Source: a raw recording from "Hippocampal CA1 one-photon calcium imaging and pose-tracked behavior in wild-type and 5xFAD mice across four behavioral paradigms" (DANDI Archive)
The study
A shared dataset of 201 miniscope sessions from 47 mice in three open-field paradigms and a contextual fear task, collected for asking how hippocampal CA1 cells represent place, movement, objects and context across days, genotypes and treatments.

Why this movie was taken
It is one recording of many, not chosen for its content. A freely moving 11-month-old male 5xFAD mouse (amyloid model of Alzheimer's disease) is on its first exposure to a fear-conditioning chamber; no shock or injection in this task has yet been given. Dorsal CA1 is imaged through a GRIN lens with a one-photon miniscope. GCaMP6s (AAV, CAG promoter) brightens as calcium rises in active neurons. Left: fluorescence, fixed contrast. Right: local dF/F above each pixel's 30th percentile, diffuse background subtracted, black 0 to white +19.1%; field-wide changes show only on the left. Pixels 2.5 µm. The clip covers 0-59.43 s, starting 75 s into the session; 178 frames, about 0.33 s apart, each averaging 10 raw frames, so faster changes are blurred. Rigid motion correction (largest shift 2.1 px); no bleaching correction. Scored freezing (s): 0.0-0.7, 9.3-10.4, 14.0-15.2, 19.8-20.9, 22.0-23.2, 26.6-27.7, 28.4-29.6, 31.0-33.6, 34.0-35.1, 35.7-37.4, 47.6-52.1. The mouse is not visible.

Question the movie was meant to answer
Which CA1 cells show calcium changes during first exposure to the chamber, when, and does their activity relate to movement or freezing?

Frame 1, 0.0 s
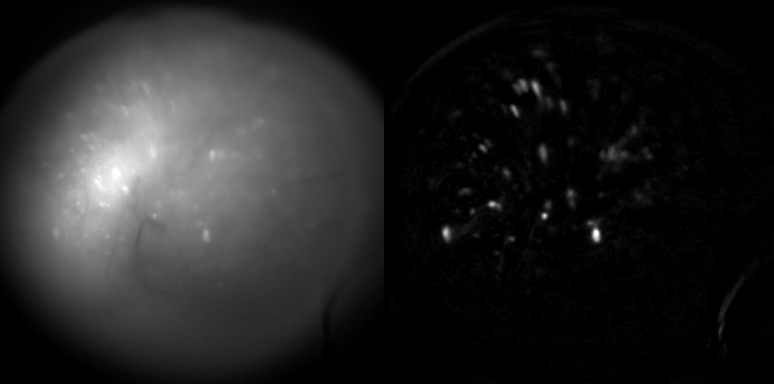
Dorsal CA1 pyramidal neurons combine entorhinal and CA3 input, and in other mice many fire in bursts at particular places, so a new chamber normally recruits a sparse, changing subset while local interneurons restrain the rest. Spikes open voltage-gated calcium channels, and GCaMP6s reports the calcium rise but decays over a second or more, so the glow outlasts the firing. CAG is not neuron-specific, so some signals could come from interneurons or glia. Amyloid in 5xFAD mice may disturb this balance; hyperactive cells are reported in amyloid models, but plaques are not visible here. The recording asks which cells become active during first exploration and whether they follow movement or immobility. With no shock given, scored freezing is best read as brief pausing, not learned fear.

At the start, the mouse is scored immobile, yet the network is not silent: roughly two dozen scattered, soma-sized spots stand above their own baselines, two of them strongly, while most of the field stays dark. These cells were probably firing just before the clip began. The densely bright patch beside a dark, vessel-like line shows little matching dF/F, so it probably reflects heavy expression or better focus rather than activity. Elongated profiles may partly be lens aberration.

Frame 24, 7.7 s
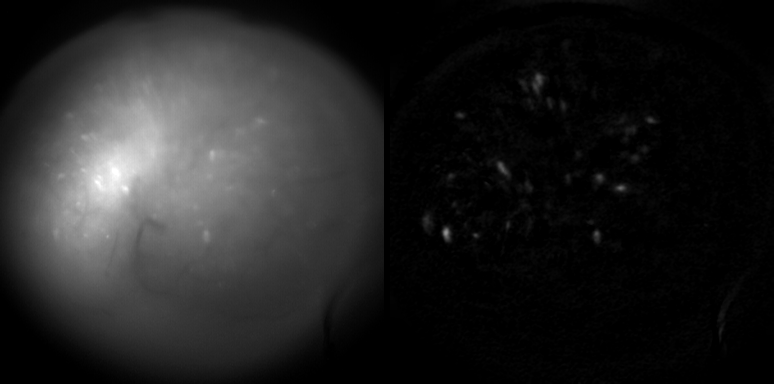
Active CA1 cells turn over within seconds while the mouse is outside scored freezing (0.7-9.3 s), so the network is being recruited in shifting subsets. A cell at the lower edge of the bright patch bursts first: it passes the display limit by 0.3 s, as the opening pause ends, with short processes that are probably dendrites, and has faded by 2.7 s. The strong cell right of the vessel stays raised through 2.7 s, then fades. By 4.0 s the clearest signals lie in a cluster farther right, and at 5.0 s few cells stand out. At 5.7 s a different combination rises abruptly, within one frame: several cells at the upper edge of the group, one above the bright patch, and two returning members, the far-left cell and a central cell first bright at 1.3-2.7 s. Most have dimmed by 7.7 s, as expected when firing stops and calcium is cleared.

These returns suggest renewed bursts rather than one long decay. Position, movement or shared network input could drive the regrouping, but without the mouse's path, place coding is only a guess. The lull at 5.0 s shows that low activity does not require scored freezing. The faint signal tracing the vessel probably reflects blood or slight tissue movement.

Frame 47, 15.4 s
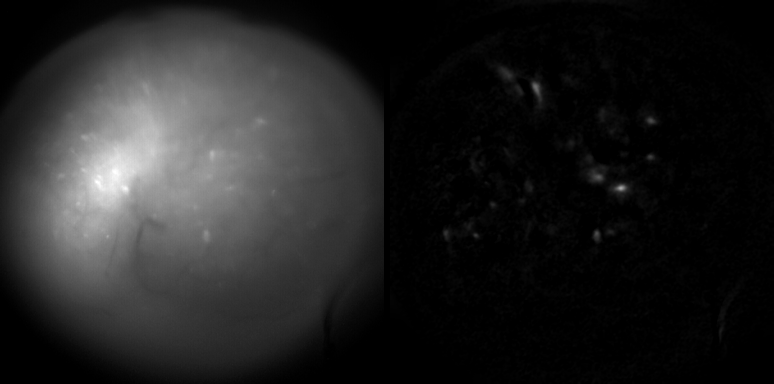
CA1 recruits another joint burst between scored pauses, about as broad as the one at 5.7 s: it starts by 12.4 s and is widest at 13.1 s. The leading cell is the one at the lower edge of the bright patch that burst at 0.3 s. It is only faintly raised at 11.4 s, then exceeds the display range by 12.4 s, with thin processes radiating from it. These are probably dendrites filling with calcium during intense firing. It shrinks by 14.1 s and is nearly gone by 15.4 s, which suits a neuronal burst better than a slow astrocyte event, though its type is unproven. Cells along the upper right join within a few tenths of a second and also fade, so shared input is plausible. The field-edge arc suggests slight tissue movement, but raw fluorescence confirms the strongest cell's rise.

Pausing does not silence the network: at 10.4 s, as the mouse finishes a pause, a central cell and one farther right are newly bright. Activity falls around the next pause (14.0-15.2 s), but much of this may be decay. At 15.4 s the right-hand cluster has weakly returned. The bright patch therefore contains a cell that fires repeatedly; two bursts cannot show amyloid-related hyperactivity.

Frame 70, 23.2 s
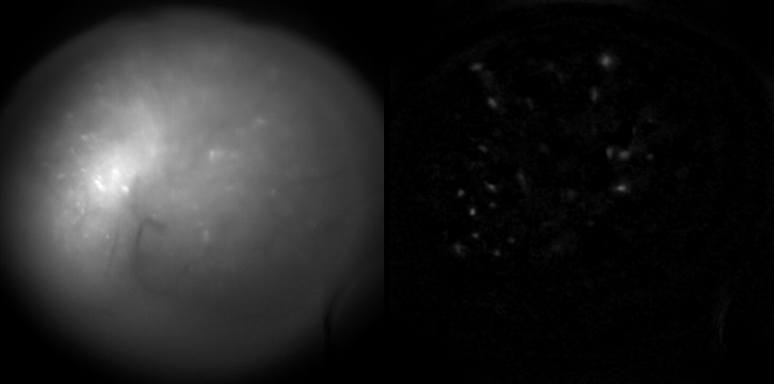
CA1 alternates between single-cell bursts, a lull and another joint burst, again with a changing membership. At 16.8 s one cell in the upper bright patch exceeds the dF/F display range, confirmed in raw fluorescence; it dims by 18.1 s and is nearly gone by 20.5 s, as expected when a burst ends and calcium is cleared. One right-hand cell flickers instead: it peaks at 15.4, 18.1, 19.5 and 21.2 s, dims between peaks, and is rising again by 23.2 s. Separate rises every 1.4-2.7 s mean repeated short bursts rather than one prolonged discharge.

Few cells stand out at 20.5 s, within a scored pause, but the upper group had already faded by 19.5 s, before it began. Between pauses, at 21.8 s, a chain of upper and right-hand cells rises together, probably through shared input. Late in the next pause these have mostly dimmed, while several small cells around the bright patch are newly raised. Pausing therefore coincides with both quiet and new recruitment, so two pauses establish no freezing code.

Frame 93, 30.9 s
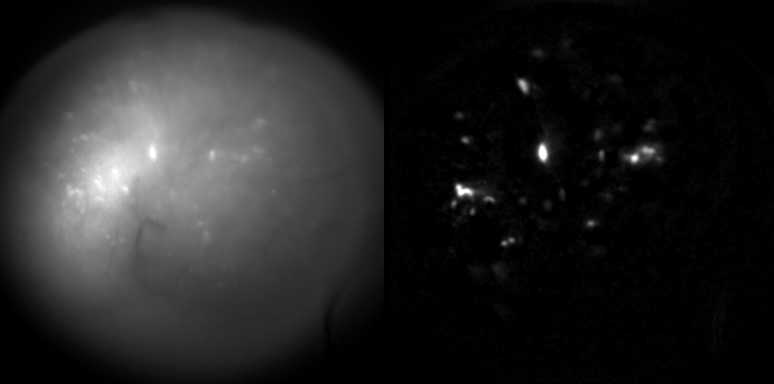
CA1 builds one joint burst, quiets, then recruits a largely different set of similar strength. The first grows from 23.8 s, while the mouse is outside scored freezing: one central cell rises, and by 25.2 s its upper neighbour, right-hand cells and the bright patch's lower-edge cell have joined. That lower-edge cell exceeds the display limit as it did at 0.3 and 12.4 s, with raw fluorescence confirming it, so the same neuron has now led or joined three bursts. The central pair stays bright through 26.9 s. Because the burst began before the 26.6 s pause, pausing did not start it. The pair's gradual dimming through 29.5 s fits slow calcium clearance after firing. One right-hand cell brightens again at 28.5-28.9 s, at the start of a pause. Fine texture and a strong edge arc around 24.5-25.5 s suggest tissue movement, so the faintest signals there are uncertain.

The second burst starts by 30.2 s in right-hand cells and a group on the patch's far side. By 30.9 s, just before the next pause, that group and one elongated cell at the patch's upper edge exceed the display range. Raw fluorescence confirms the single cell. Little had marked these at 29.5 s, so they were probably recruited by fresh shared input. Joint bursts around 13, 22, 26 and 31 s all preceded scored pauses, though the 5.7 s burst led the next pause by more than 3 s; slowing could contribute, but pauses are frequent enough for coincidence.

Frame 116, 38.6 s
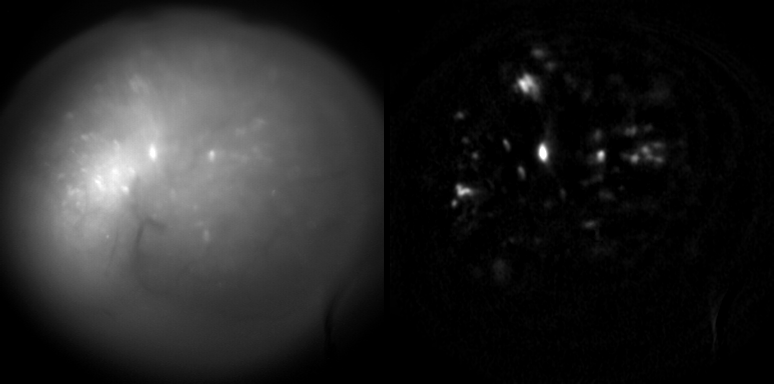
CA1 now brings back a recognisable core group, rather than an almost wholly new one each time. The elongated cell at the upper edge of the bright patch, a cell above it and the group on the patch's far side rise together at 30.9, 35.9 and 38.6 s, while membership farther right varies and broadens at 38.6 s. They lie roughly 180-300 µm apart, so one blurred source cannot explain their joint rises. Faint extensions from the elongated cell may be dendrites. Shared excitatory input to connected or co-tuned cells probably reactivates them. After the first two events the elongated cell loses half its rise in about 0.6 s, similar to an indicator described as having GCaMP6s-like decay (PMC4846379), so clearance after firing can explain the fading; the far-side group lingers longer after 30.9 s.

Between these events, a cell beside the vessel brightens abruptly at 32.9 s, late in a scored pause and with the core fading, then dims by 34.9 s, so its firing is probably separate and does not need movement. The 35.9 s burst is already rising at 35.6 s, in the short gap before the pause at 35.7 s, then fades inside that pause, so it fits the earlier hint that bursts precede pauses. The 38.6 s burst does not: it follows a pause.

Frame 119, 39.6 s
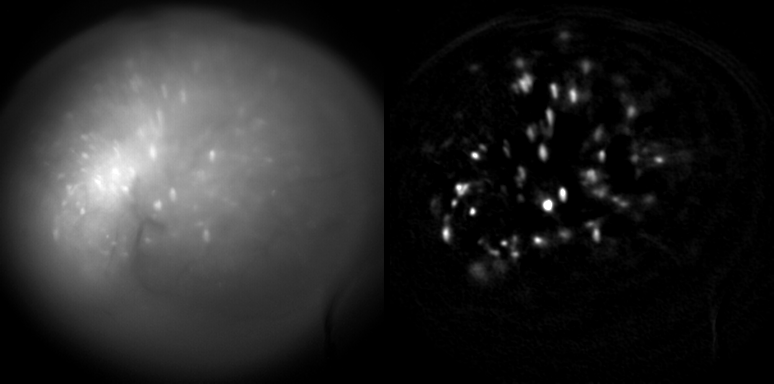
CA1 moves from the core group's burst into a much broader recruitment while the mouse is outside scored freezing, so many more cells are now firing, or have just fired, within about a second. They join in steps: cells along the lower and outer margins of the bright patch rise by 38.9 s, and one just right of the vessel goes from faint to beyond the display range by 39.3 s. By 39.6 s its neighbour and a pair near the upper cell group have followed. The core's elongated cell dims progressively, while the cell group above it fades only a little, as slow calcium clearance would allow.

The recruitment comes as the mouse starts to move: its video-scored body motion index averages 132 over 38-40 s, up from 31 in the two seconds before. The staggered onsets suggest successive drive to different cells during this movement, although a run of network bursts could also do it; one brief sharp-wave ripple would not by itself explain this spread. Edge arcs indicate slight tissue or focus shift, which could add faint signals, but raw fluorescence confirms the strongest newcomers. Amyloid-related hyperexcitability could contribute, but this burst alone cannot show it.

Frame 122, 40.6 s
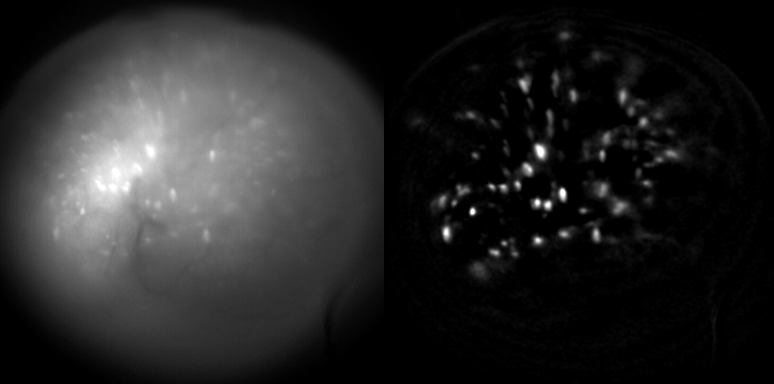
CA1 keeps its broad recruitment going by passing activity to new cells as earlier ones subside, with the mouse still outside scored freezing. The core's elongated cell, dim through 40.0 s, rises again at 40.3 s and exceeds the display range by 40.6 s, so it probably fired afresh. By then a chain of neighbours through the bright patch has joined it, and raw fluorescence confirms these rises. A small cell beside the strong one near the vessel is faint at 40.3 s and nearly matches it at 40.6 s, while blurrier cells farther right, perhaps out of focus, strengthen too.

The strong cell near the vessel wanes gradually and its right-hand neighbour stays bright, as slow GCaMP6s decay or continued firing would allow. One upper cell peaks at 40.0 s, then dims. Because CA1 pyramidal cells excite one another only sparsely, the chain more likely reflects successive shared CA3 or entorhinal input than cell-to-cell spread. Slight focus shift may alter the faint upper streaks.

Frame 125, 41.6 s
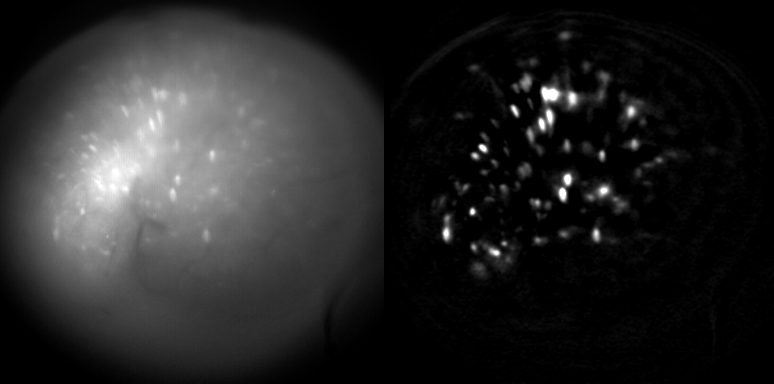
CA1 hands its activity to a new set of cells while the mouse remains outside scored freezing, so the broad episode is now turnover rather than simple growth. The core's elongated cell dims by 41.0 s and is almost gone by 41.3 s, and the adjoining chain and the pair beside the vessel also weaken. Meanwhile an elongated upper cell strengthens from 41.0 s, small cells along the patch's upper-left margin follow by 41.3 s, and a close pair at the top of the upper group appears abruptly at 41.6 s, beyond the display range. A cell directly above the persistently bright one right of the vessel appears at 41.3 s and also reaches that limit. Raw fluorescence confirms the strongest newcomers.

Changing excitatory input and local inhibition probably select successive groups, perhaps during movement. However, the core cell's loss is too fast for GCaMP6s decay alone, and edge arcs persist, so local focus shift may exaggerate the exchange. Several steady cells argue against a uniform shift.

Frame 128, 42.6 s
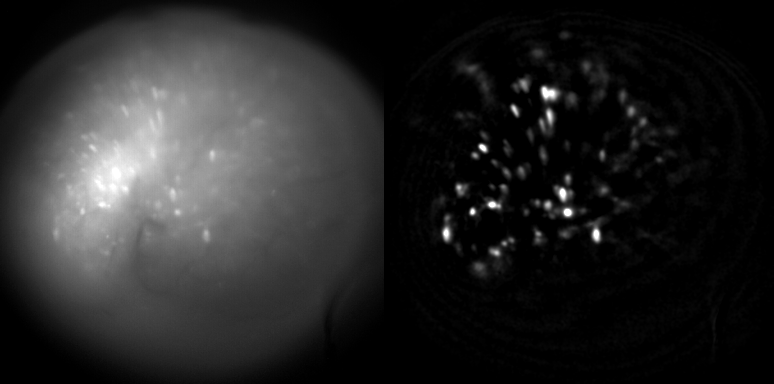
CA1 continues its turnover in the same region while the mouse stays outside scored freezing: individual cells start firing beside neighbours whose calcium is already falling. The cell above the persistently bright one right of the vessel fades stepwise from 41.6 s, while another just below that persistent cell appears at 42.0 s and exceeds the display range by 42.3 s. By 42.6 s the cell at the lower edge of the bright patch has also risen sharply, the same neuron that burst at 0.3, 12.4 and 24.8 s, now with a largely different set of partners. Raw fluorescence confirms both rises. The close upper pair shrinks only slowly, whereas right-hand cells dim more clearly.

Onsets this local and sequential favour separate bursts over a field-wide shift, and the gradual fading fits calcium clearance better than the abrupt core loss at 41.3 s did. Changing excitatory input and local inhibition probably select these cells; neighbours need not be connected or share a place field. The diffuse upper-left streak, strongest at 42.3 s, may be out-of-focus neuropil or slight tissue movement rather than a cell.

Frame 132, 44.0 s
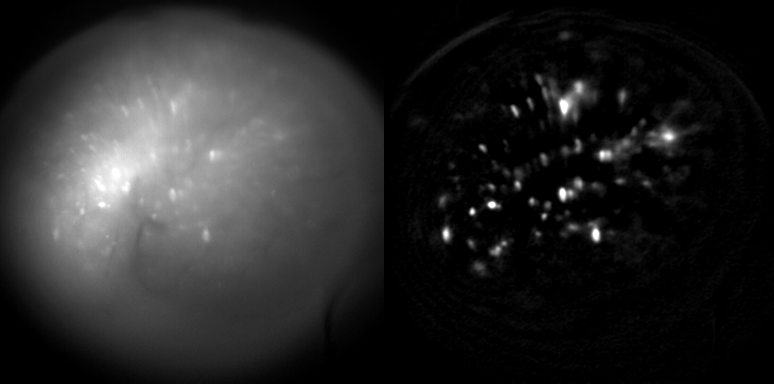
CA1's active set moves away from the bright patch toward the upper and right-hand cells, while the mouse remains outside scored freezing. By 43.0 s the persistently bright cell right of the vessel has gained a bright right-hand neighbour, and cells below the patch have brightened. The cell below the persistent one dims steadily through 44.0 s, as calcium clearance would allow. A right-hand cell then builds from 43.3 s and reaches the display limit by 44.0 s. One farther out goes from faint to intense in the last step, as does a cell beside the fading upper pair, first raised at 43.0 s.

The slow build suggests repeated firing, and the late jumps probably reflect fresh bursts under shared input. Haze around both late cells could be dendrites, neuropil or out-of-focus neighbours. However, a stronger edge arc and sharper raw streaks at 44.0 s suggest tissue or focus shift, so the faint new diagonal chain of spots is doubtful. Raw fluorescence does support the strongest rises.

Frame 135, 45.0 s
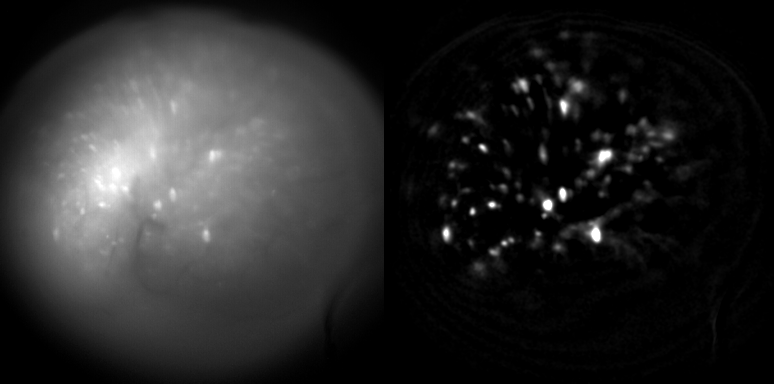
CA1 keeps recruiting individual cells while the mouse stays outside scored freezing, and calcium may now be filling one neuron's dendritic tree. Around the bright cell below and right of the persistent one, processes spread from 44.3 s, and by 45.0 s some reach roughly 150 µm from the soma. Such a broad arbor in the imaging plane suggests an interneuron, since pyramidal dendrites run mostly across the layer. However, a line also sharpens along a dark vessel near the field edge, so capillaries or neuropil exposed by a focus shift remain possible.

The right-hand cell and its close neighbour merge into one strong signal by 44.3 s, probably from renewed firing, while the cell farther out dims steadily as calcium clears. Beside the vessel, the cell that led the recruitment at 39.3 s returns: faint at 44.3 s, it rises at 44.7 s and exceeds the display range by 45.0 s, confirmed in raw fluorescence, so it is firing again rather than joining for the first time. A neighbour's steadiness argues against local focus alone. The earlier diagonal chain fades with the edge arc, supporting its movement origin.

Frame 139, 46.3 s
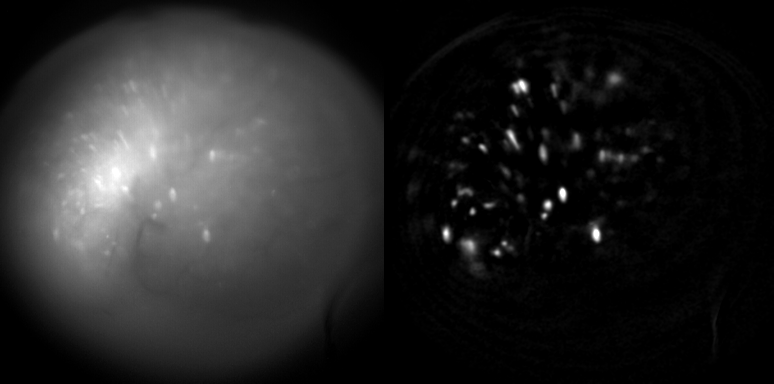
CA1's broad episode is now subsiding, though some cells still fire, and the decline begins before the next scored freezing at 47.6 s, so immobility scored as freezing did not trigger it. It runs alongside slowing: the body motion index falls from 84 over 44-46 s to 52 over 46-48 s. Around the bright cell below and right of the persistent one, the branching processes fade steadily and are almost gone by 46.3 s, while the soma stays at the display limit. Thin dendrites clear calcium faster than a soma, so this suits one neuron's arbor. The line along the field-edge vessel persists, which weakens a shared focus explanation without excluding it.

The right-hand pair and the upper cell dim gradually, as calcium clearance would allow. Meanwhile the core group of 30.9, 35.9 and 38.6 s returns: its elongated cell and the far-side group peak together at 45.7 s and then wane, and the cell above them climbs to the display limit by 46.3 s. This return amid a different set of active cells strengthens the case for shared drive to the core. Another cell between these two core cells appears at 46.3 s, probably in a fresh burst. The diffuse rise low on the patch's outer side coincides with a stronger edge arc, so tissue movement may contribute.

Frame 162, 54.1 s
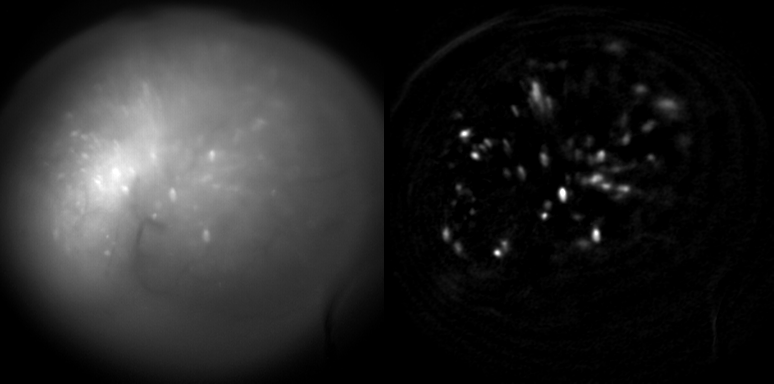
CA1 enters its sparsest activity since the broad episode during the longest scored freezing bout (47.6-52.1 s), then recruits widely again. Most upper and right-hand cells have dimmed by 49.0 s, continuing a decline that began before freezing, so immobility may deepen the quiet without causing it. Quiet is relative: the mouse is now almost motionless (motion index 5 over 48-50 s and 19 over 50-52 s), yet about as much of the field is active as in the larger bursts of the first 38 s, so stillness alone does not silence CA1.

The remaining firing is selective. One cell at the bright patch's upper-left margin appears at 48.4-48.7 s, about a second into the bout, stays intense through 53.4 s and weakens by 54.1 s, probably from repeated firing and then calcium clearance. It is a candidate immobility-related cell, but one bout cannot show tuning. The persistent cell right of the vessel dips at 50.4-51.4 s while the cell directly above it peaks, then regains its signal by 52.0 s, still within freezing, so it probably fired afresh. Its lower-right neighbour stays bright throughout.

By 54.1 s, after freezing, a right-hand group and a diffuse upper streak rise. The strong edge arc, faint or absent during freezing, suggests tissue shift with renewed movement, which may exaggerate this contrast.

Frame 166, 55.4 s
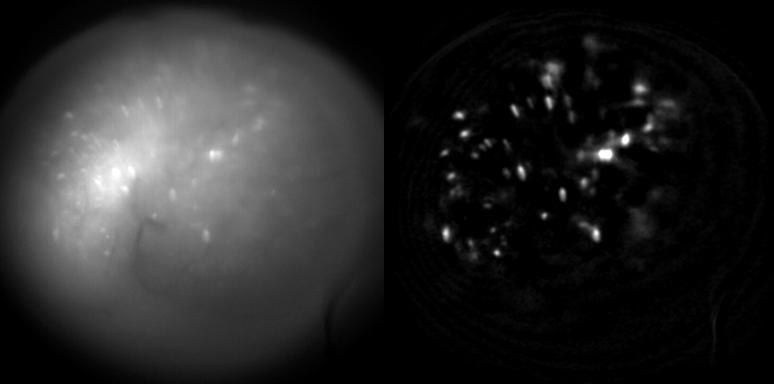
CA1 carries its post-freezing recruitment into a sharp joint burst, with different cells joining at different rates. A cell just above and right of the persistent one builds from 54.4 to 54.7 s, then wanes, while two right-hand cells above it brighten together. By 55.4 s one of these, now merged with a close neighbour, and a cell farther along the same line jump to the display limit. Raw fluorescence confirms this jump, so fresh bursts under shared excitatory input are likely. The persistent cell instead dims from 54.7 s, as reduced firing and calcium clearance would allow.

The field-edge arc fades before the strongest burst, so the tissue shift that it suggests is unlikely to explain it. The first upper streak fades with the arc, which supports a movement contribution there, but a blurry cluster and elongated cells rise nearby by 55.4 s, perhaps including out-of-focus neurons. The burst grows with the mouse's movement: the body motion index climbs from 19 late in freezing to 88 over 52-54 s and 208 over 54-56 s. That fits increased excitatory drive during movement, but it does not show whether speed, place or arousal matters.

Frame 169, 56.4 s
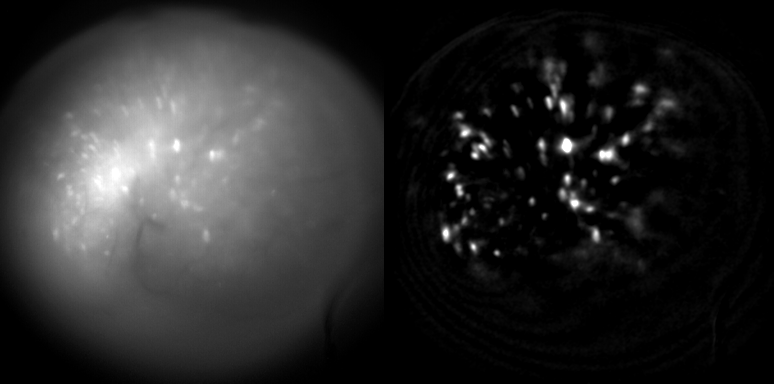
CA1 shifts its joint burst from the right-hand cells toward the middle of the field within about a second, while the mouse stays outside scored freezing. The merged right-hand pair holds at the display limit through 56.1 s and begins to separate as it dims at 56.4 s; its neighbour farther along fades from 56.1 s, as slow calcium clearance would allow.

Two cells between the bright patch and that pair go from dark at 55.7 s to bright at 56.1 s. Only the right one then climbs beyond the limit, so it probably kept firing; a thin process beside it may be a dendrite. Just below, a cluster right of the vessel joins by 56.4 s, along with small cells on the patch's upper-left margin and one in the upper group. Raw fluorescence confirms the central rises.

Successive excitatory inputs probably recruit these groups. Slight tissue movement may add faint signals, but simultaneous fading and rising argue against one uniform focus shift.

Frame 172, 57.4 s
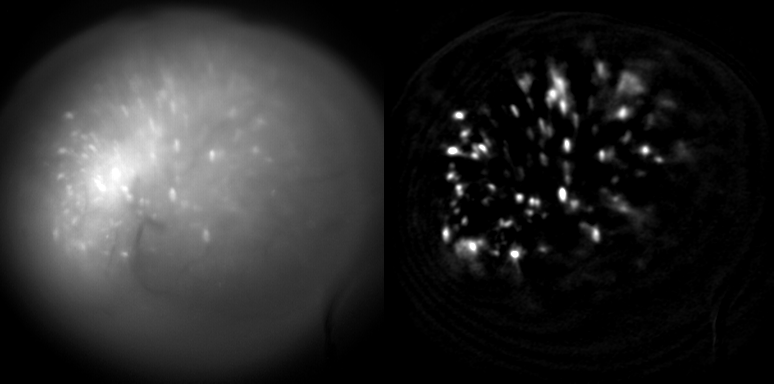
CA1 reaches the broadest recruitment seen so far as the mouse moves most vigorously (body motion index 336 over 56-58 s, outside scored freezing): by 57.4 s about a quarter more of the field is above baseline than at the 44.3 s peak. The central cell that led at 56.4 s shrinks steadily, as slowing firing and calcium clearance would allow. A cell beyond the right-hand pair jumps to the display limit at 56.7 s and begins to dim by 57.4 s. In the cluster right of the vessel, the leading cell fades as its upper-left neighbour, the persistent cell, regains its full signal by 57.1 s, probably by firing again, together with a row of small cells nearer the vessel.

By 57.4 s two cells along the patch's lower margin have risen sharply, one with short processes that are probably dendrites; raw fluorescence confirms this cell. Opposite changes in close neighbours favour separate bursts, probably selected by changing excitatory input and local inhibition. The diffuse upper streaks are less certain: the edge arc strengthens at 57.1 s and raw streaks sharpen by 57.4 s, so tissue or focus shift probably contributes.

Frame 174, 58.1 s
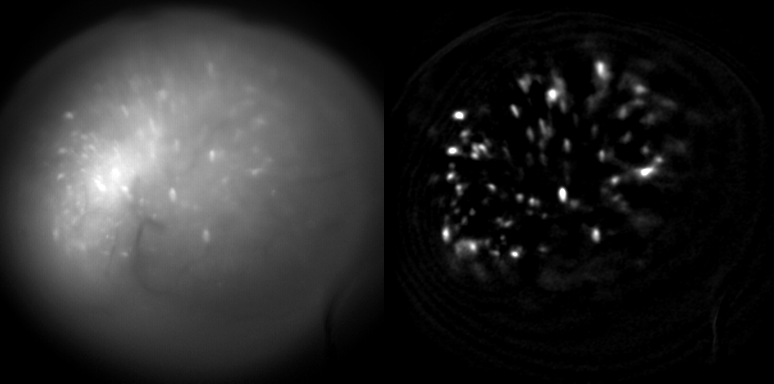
CA1's joint burst now narrows and moves outward: most central and lower cells quiet while a few upper and right-hand cells start firing, with the mouse still outside scored freezing. A cell in the upper group exceeds the display limit at 57.8 s and begins to shrink by 58.1 s, while another farther right rises with it and stays bright. Beyond the right-hand pair, a cell that is dark at 57.4 s appears faintly at 57.8 s and reaches the limit by 58.1 s, as a small neighbour on its inner side also strengthens. Raw fluorescence supports these three main rises, so fresh bursts are likely; the drawn-out signal around the last could be dendrites or blurred neighbours.

The central cell, the small cells near the vessel and the two lower-margin cells dim gradually, as calcium clearance would allow, whereas the bright cell right of the vessel holds, probably through continued firing. The diffuse upper-right patch breaks into fainter spots as raw streaks soften, so a focus shift may contribute there.

